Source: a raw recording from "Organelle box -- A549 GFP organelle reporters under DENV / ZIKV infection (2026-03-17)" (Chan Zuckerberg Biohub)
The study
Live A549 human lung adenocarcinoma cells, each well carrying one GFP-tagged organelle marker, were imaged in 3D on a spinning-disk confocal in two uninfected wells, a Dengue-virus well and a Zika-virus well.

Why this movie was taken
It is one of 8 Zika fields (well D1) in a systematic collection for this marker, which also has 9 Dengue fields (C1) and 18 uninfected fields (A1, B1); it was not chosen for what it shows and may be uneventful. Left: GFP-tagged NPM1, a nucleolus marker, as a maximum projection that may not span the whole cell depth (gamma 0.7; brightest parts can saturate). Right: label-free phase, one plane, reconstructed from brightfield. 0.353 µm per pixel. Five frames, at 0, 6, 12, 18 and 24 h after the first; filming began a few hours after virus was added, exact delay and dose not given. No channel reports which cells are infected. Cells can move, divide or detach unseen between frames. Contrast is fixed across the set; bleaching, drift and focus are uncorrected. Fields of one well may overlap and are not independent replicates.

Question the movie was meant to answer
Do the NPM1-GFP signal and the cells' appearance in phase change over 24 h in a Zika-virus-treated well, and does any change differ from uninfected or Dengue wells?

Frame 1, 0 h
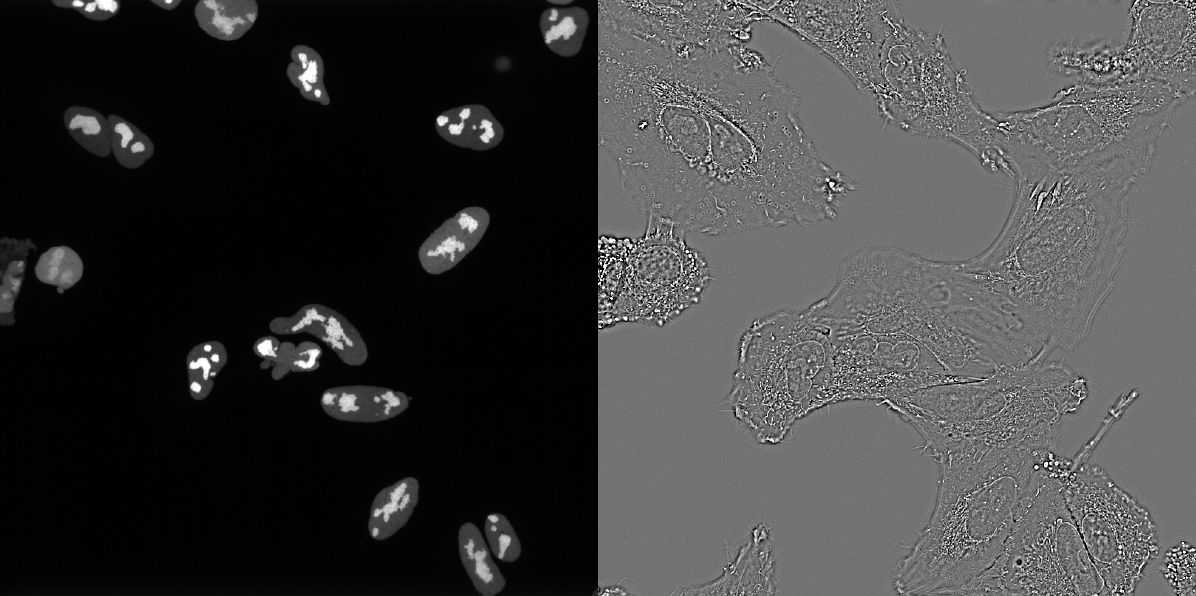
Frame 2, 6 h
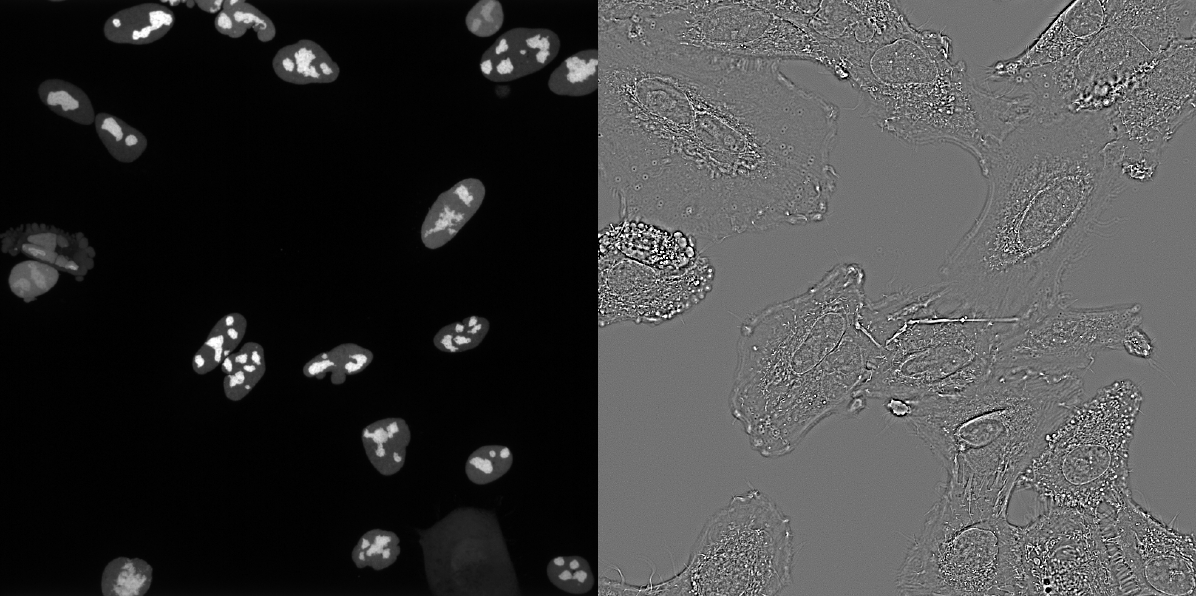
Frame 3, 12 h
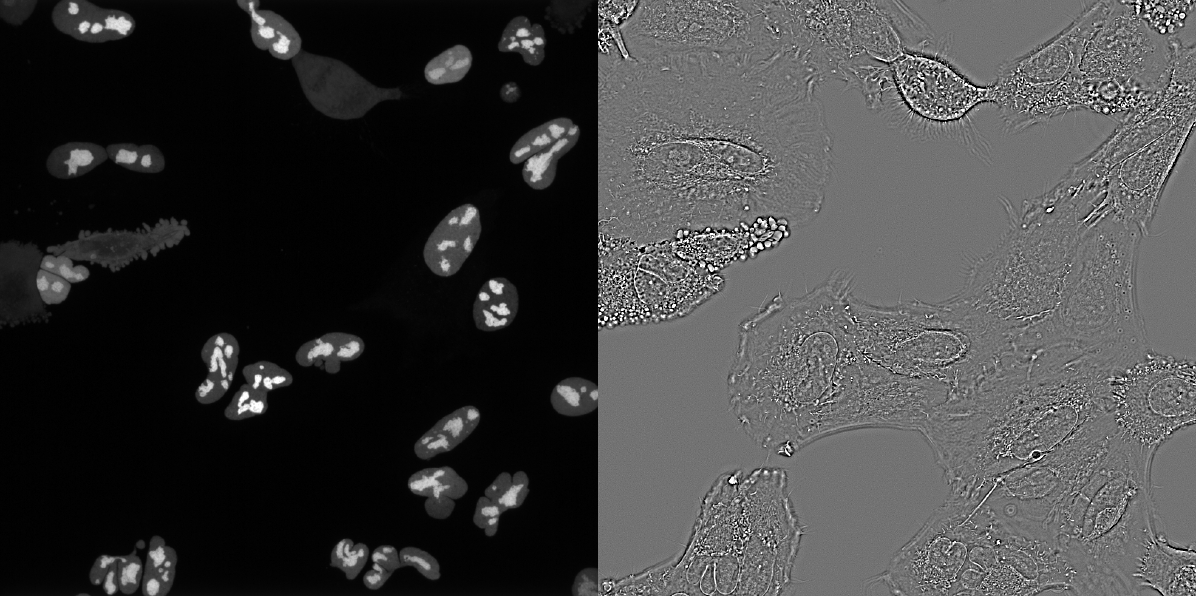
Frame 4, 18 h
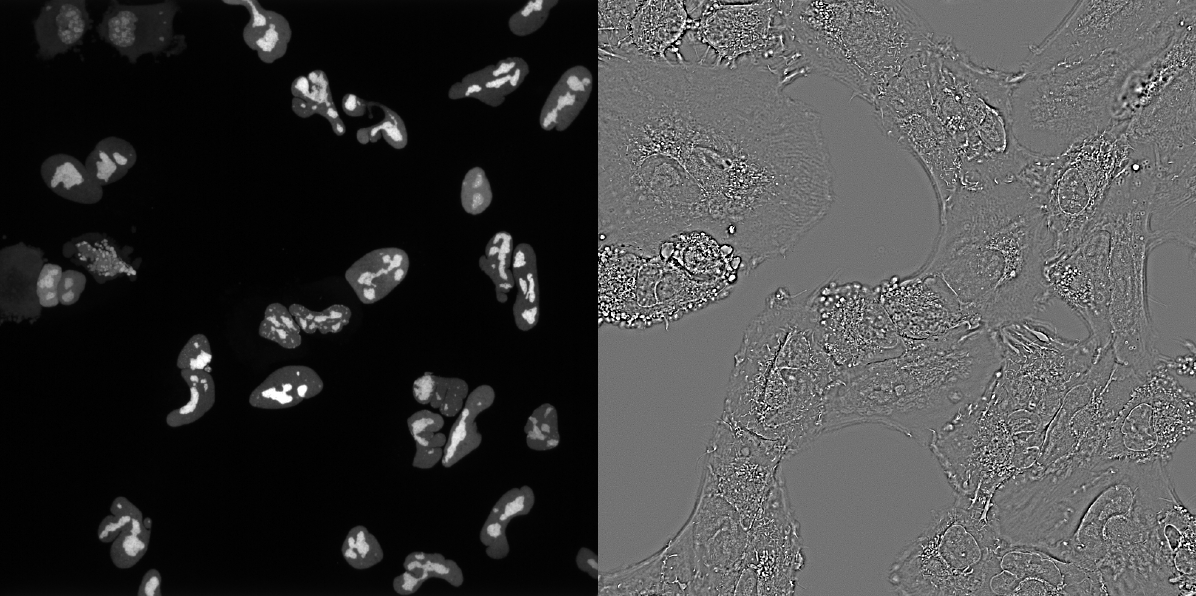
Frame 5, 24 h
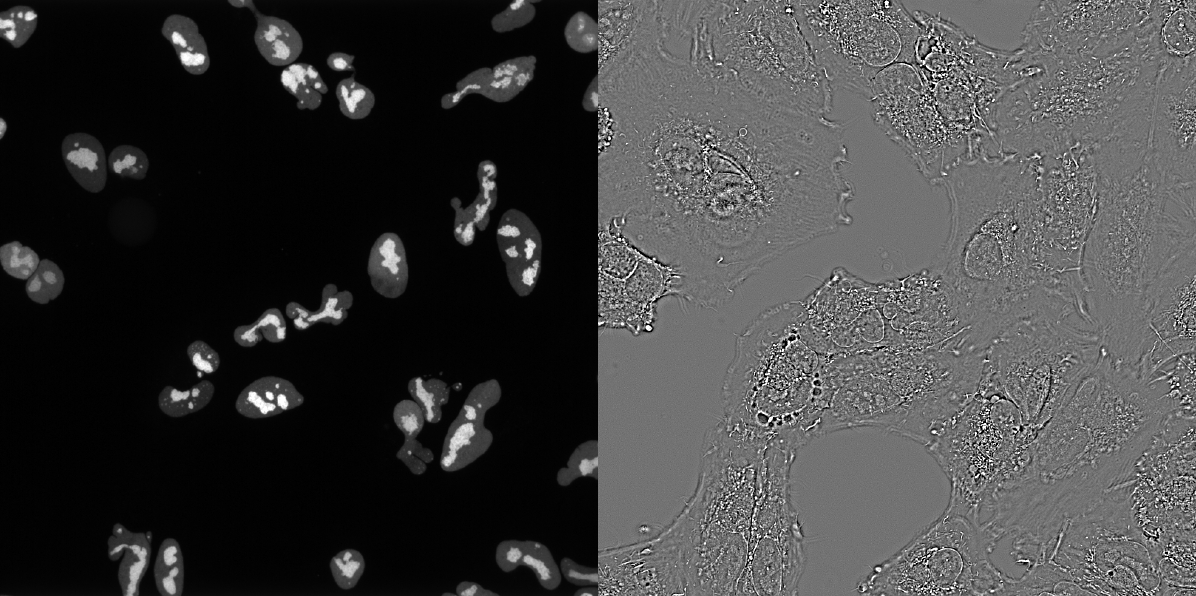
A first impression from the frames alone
Nuclei become lobed and cleft while NPM1-rich nucleoli stay assembled. Seen: smooth oval nuclei dominate at 0-6 h, whereas many are cleft, pinched or multilobed from 12 h, and most keep bright branched nucleoli. This separates nuclear shape control from nucleolar assembly. Inference: the lamina, cytoskeletal or ER forces, or nuclear reassembly after mitosis changed while the nucleolar condensate was spared. The notes' blind scoring found more lobing in two Zika fields and one Dengue field than in uninfected fields, but one uninfected field came close and infection is unmarked.

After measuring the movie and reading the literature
Nuclei turn lobed over a day with Zika
In one Zika-treated well of human lung cells, deeply cleft or lobed nuclei rose from 4 of 35 to 41 of 81 over 24 hours across three fields, while uninfected fields stayed near one in four (9 of 35, then 16 of 60); whether the virus causes this is untested because infected cells were not marked.

What is not tested comes first: no channel marks infected cells, every Zika field comes from one well, and five frames 6 h apart cannot follow nuclei through division. Cause and mechanism are therefore inference.

What is seen is a change in nuclear shape. A spread A549 nucleus is usually a smooth oval. In the main Zika field many become cleft, multilobed or joined by thin strands from 12 h. Solidity below 0.9 rises from 0.17 of nuclei at 0 h to 0.45-0.50 at 18-24 h; by eye, in shuffled crops, 2 of 11 become 10 of 20. The rise occurs in 3 of 3 Zika fields examined, 4/35 to 41/81 nuclei together, and in 0 of 3 uninfected fields, 9/35 to 16/60. One uninfected folder was identified only by its number; without it the controls read 5/23 to 8/36. Controls thus carry a steady minority of lobed nuclei, and the Zika fields start lower, which enlarges their rise. One control touched 0.36 at 12 h by solidity. Dengue, one sparse field, went from 4/9 to 6/13 and is undecided.

The difference persists at several solidity cuts and at similar local crowding. Maximum projection can fuse overlapping nuclei into false lobes, but controls share the pipeline, merged pairs were excluded by eye, and several selected nuclei show matching indentations in single-plane phase. My scoring was not fully blind.

The nucleoli stay assembled at this resolution: NPM1 contrast is 3.32 in lobed and 3.27 in smooth Zika nuclei. 'Not grossly dispersed' is as far as gamma-coded, partly saturated images go.

Published work offers a route. Zika and West Nile replication vesicles gather on one side of the A549 nucleus by about a day (PMC13288479), and the Zika compartment is a toroid beside the nucleus; such a body could dent it. My phase test did not support this: cytoplasm in clefts was grainier than elsewhere in uninfected cells too, without a significant Zika difference. Faulty nuclear reassembly is an equal rival. Two division sequences in the main field end in lobed pairs, but so does one uninfected division. Automated tracking was too error-prone to decide.

I put virus association at about 0.65. No search hit or passage read reported Zika-driven nuclear lobing, but papers were read in passages and two older ultrastructural studies cited in a check were not opened. Replicate wells, viral and lamin staining at 24 h and minute-scale imaging through mitosis would settle it.

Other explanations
1) Faulty nuclear reassembly after mitosis, about 0.3 as the main route. For: in the main movie a mitotic cell at 12 h is followed by a lobed pair at the same place at 18 h, and an early-G1 pair at 18 h by a multilobed pair at 24 h (2 sequences by eye, identity inferred across 6 h gaps). ZIKV causes mitotic abnormalities in neural progenitors (PMC5180086, abstract only). Against as virus-specific: 1 uninfected mitosis (uninf2_3, 18 h) is also followed by two heavily lobed nuclei. Object numbers roughly double in both groups (uninfected 14-18 to 28-32, Zika 16-22 to 30-46), so more division alone is unlikely. Tracking gave smooth-to-lobed links in 12/49 Zika, 3/68 uninfected and 0/13 Dengue nuclei, but many Zika crops show mis-links: lobing without division is not demonstrated, nor is lobing only after division.
2) Well, seeding or crowding effect unrelated to virus, about 0.3. Against: Zika fields start at or below control lobing and then diverge; crowding-matched comparison keeps the difference. Not excludable with one well.
3) A549 background lobing. Explains the steady minority in controls and perhaps DENV_7 at 0 h (4/9), not the Zika rise.
4) Dying cells. A few fragmented nuclei in ZIKV_4 and ZIKV_6 fit; most lobed nuclei keep assembled nucleoli. Not separately counted.
5) Segmentation or projection. Contributes some false lobes; unlikely to give the whole rise, given visual scoring with merges excluded and the same pipeline in controls.

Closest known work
Nearest: PMC13288479 (opened, passages). Same virus, cell line and time scale: ZIKV/WNV replication vesicles cluster on one side of the nucleus in A549 (about 65% of WNV-infected cells at 24 hpi), with microtubule acetylation and aggresomes. It measures the shape of the viral cluster; the keyword passages (nuclear, lobed, misshapen, deform, indent) showed no nuclear-shape measurement. What is left as new here: the time course of nuclear lobing with assembled NPM1.
PMC13517270 (opened, passages): ZIKV replication compartment is a toroid beside the nucleus and NS3 alone builds a similar one; no match for nuclear shape, nuclear morphology, kidney, deform or indent.
PMC10754076 (opened, passages): ZIKV compartments move to and merge at the nucleus; no nuclear-shape result in passages read.
PMC10766649 (opened, passages): SUN2/LINC supports flavivirus cytoskeleton rearrangement; no nuclear-shape result in passages read.
PMC8435300 (opened, passages): EM of ZIKV factories in glioblastoma cells; no nuclear lobing in passages read.
PMC5180086 (not opened, abstract): ZIKV mitotic abnormalities in neural progenitors.
Rossignol 2017 and Cortese 2017 (not opened; seen as citations) may describe nuclear changes, so the novelty is provisional.

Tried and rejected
- Phase granularity in clefts as a sign of a viral factory: raised in all conditions, no Zika/uninfected difference (p = 0.34). Counts against the favoured route.
- Perinuclear granularity, lobed v smooth nuclei: little and inconsistent difference across fields.
- Tracking to separate interphase from post-mitotic lobing: many links wrong on inspection; not used.
- Counting dividing cells by diffuse GFP: too crude (0-9 objects per frame); not used.
- First global threshold missed dim nuclei; replaced in a check, same direction.
- Crowding as sole cause: not supported by neighbour-matched comparison.
- NPM1 dispersal in lobed nuclei: none found.
- Dengue effect: undecided, one sparse field.
Not run: independent second scorer, per-cell infection, second Zika well (none exists), 3D shape (only projections available).

